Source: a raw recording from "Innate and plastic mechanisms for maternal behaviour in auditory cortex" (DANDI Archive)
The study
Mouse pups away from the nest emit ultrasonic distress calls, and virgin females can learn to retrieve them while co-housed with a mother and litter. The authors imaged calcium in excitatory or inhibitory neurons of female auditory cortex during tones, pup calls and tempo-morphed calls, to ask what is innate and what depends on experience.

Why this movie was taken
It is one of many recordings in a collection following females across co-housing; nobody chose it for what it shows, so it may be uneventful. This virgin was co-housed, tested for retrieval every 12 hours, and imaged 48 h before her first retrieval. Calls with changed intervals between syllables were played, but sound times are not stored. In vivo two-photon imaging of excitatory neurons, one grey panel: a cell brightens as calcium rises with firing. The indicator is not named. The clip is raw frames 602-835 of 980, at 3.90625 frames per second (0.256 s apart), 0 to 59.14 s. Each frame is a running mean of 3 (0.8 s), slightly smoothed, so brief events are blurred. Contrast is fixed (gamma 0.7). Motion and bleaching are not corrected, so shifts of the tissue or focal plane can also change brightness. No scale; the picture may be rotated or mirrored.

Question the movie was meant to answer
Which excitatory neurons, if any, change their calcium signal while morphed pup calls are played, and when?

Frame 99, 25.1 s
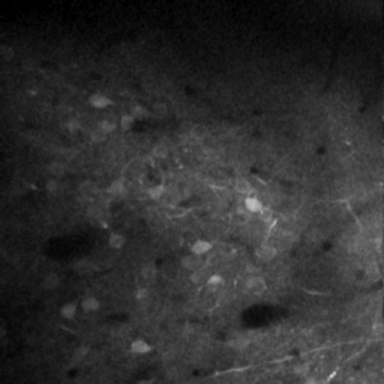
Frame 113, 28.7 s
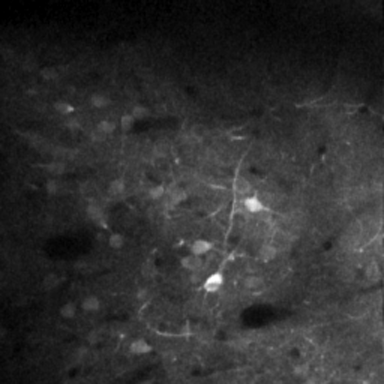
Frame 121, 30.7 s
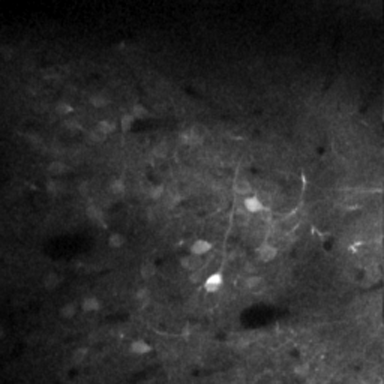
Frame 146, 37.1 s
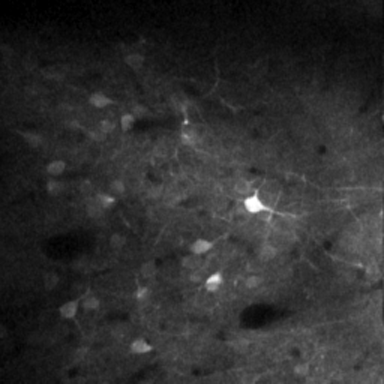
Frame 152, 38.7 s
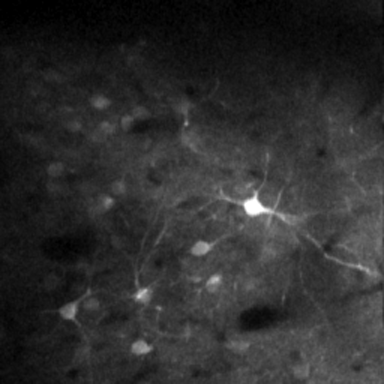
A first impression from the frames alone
One oblique branch of the split neuron lights repeatedly, usually without the main ascending dendrite. Seen: the same oblique segment, with a bright spot near its outer end, appears at about 26.9 s, 32.0 s, 44.8-46.3 s and 50.7-51.2 s. The long ascending dendrite is strongly lit only near 28.2-31 s. Near 45 s the soma is far below its 28-31 s level and rises little while the branch stands out. In the 26-29 s event the branch comes first and the main shaft follows one to two seconds later, with the larger somatic rise. Known: in other cortical neurons, calcium can be confined to single branches by local spikes or synaptic input, and back-propagation can depend on firing rate. Inference: this branch may have its own input or excitability and may sometimes lead the whole-cell event. A fibre of another cell crossing next to the soma would look similar.

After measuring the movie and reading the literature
Flickering "branch" is probably another cell's passing fibre
A short slanting process near a nerve cell lit up strongly six times in three recordings without that cell's main branch, and it was not seen in the cell's one large, cleanly testable whole-cell event, so it probably belongs to another neuron, although no depth images exist to prove it.

In a dense field of labelled neurons, a process that appears to touch a cell need not belong to it. No z-stack or single-cell label exists here, so ownership cannot be settled; what follows is functional evidence about one structure in one mouse.

The first reader saw a slanting segment above the 'split' neuron light repeatedly, usually without its ascending dendrite. The flashes are real at three of the four listed times, with drift of half a pixel or less. Across three recordings of this field the segment has six strong events, and the shaft is silent in all six; the soma rises modestly in two. The shaft follows the soma (r 0.74), the segment barely (r 0.16-0.24).

The test of ownership is whether the segment lights when the whole cell does. In four of four shaft events the lower segment does not rise, but two came while the segment was decaying from its own event and one was weak. The claim therefore leans on one strong, clean event, in recording 706 at 34 s. There the shaft rises 13 SD and left, upper-left and right-hand branches appear, while the slanting line does not. Adding the segment's own earlier signal back at half size makes it visible, so a comparable response would not have been hidden; a quarter-size one might have been.

Some measurements point the other way. The segment's upper part rose 7.9 SD with the shaft at 20.5 s in 706, while its lower part fell. The region also rose with the shaft at 39.4 s, though not as a distinct line. In the main movie it was still above baseline at 28.7 s. A faint continuation along the soma's flank is only suggestive (P 0.03 uncorrected beyond the soma, 0.075 over it) and would also fit a process that joins the soma. No owner was found.

The imaging could produce the appearance: one optical plane merges structures close in depth, and a true horizontal branch crosses the segment. The 0.8 s averaging blurs onsets, so 'branch first, shaft later' cannot be read as spread within one cell; it would not create the separate flashes. The clip is about a quarter of the recording.

A foreign fibre is the likelier reading, about 75%. A real branch with local events and failed back-propagation is about 20%: slices contain such low-calcium branches, but in vivo reports find soma-independent branch events rare. The nearest study, PMC6821494, already reports isolated branch events with known ownership. The record does not mention dendrites and the source paper could not be opened. Untested: owner, mechanism and any link to sound.

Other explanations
A. A real oblique dendrite of the split cell with local spikes or input and weak back-propagation, about 20%. For: its lower end meets the stem within resolution; the AGAINST items above; low-bAP-calcium branches exist in layer 2/3 slices (PMC8979587). Against: sister branches light and this one does not in the single strong clean event; in vivo, soma-independent branch events are rare.
B. Dendrite of the bright neuron at (255,205), about 3%. For: the upper end bends towards it; that soma also rose at 26.6 s. Against: its 16 s rise and near-saturated 37-54 s plateau are not followed; r 0.24.
C. Dendrite of the neighbour at (192,262), under 2%. For: r 0.71 in 711, r 0.57 in main. Against: its large rise accompanies only one of the segment's events, 711 11-13 s.
D. Motion, focus or noise, under 1%: sub-pixel drift, same thin shape in three recordings.

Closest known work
Nearest: PMC6821494 (opened, passages), layer 2/3 and 5 dendrites with soma or trunk in behaving mice. Same: branch signal without soma, reported as rare, most transients global. Differs: dendrite ownership was established there. Nothing new is left here unless a junction is shown.
PMC6974354 (opened, passages): V1 layer 5, about 3% branch-specific tuft events. Differs: tuft and tracked trunk.
PMC8979587 (opened, passages): some layer 2/3 branches show no bAP calcium; best support for rival A. Differs: not in vivo imaging of spontaneous or sound-driven activity.
PMC6664352 (opened, passages): review of interpreting somatic, dendritic and axonal calcium signals; mentions neuropil contamination. The passages read describe no such fibre.

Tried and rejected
Neighbour at (192,262) and bright neuron as owners. Tracing the fibre beyond the lower left of the soma: no clear continuation. Using main 28-29.5 s as evidence that the oblique stays dark: withdrawn, because the oblique was already lit and decaying. Onset order at 26-29 s: a 0.8 s running mean and two overlapping processes make it unreadable. Unaveraged frames and the rest of the 980 frames were not available, so the reader's proposed all-frame check was not run.

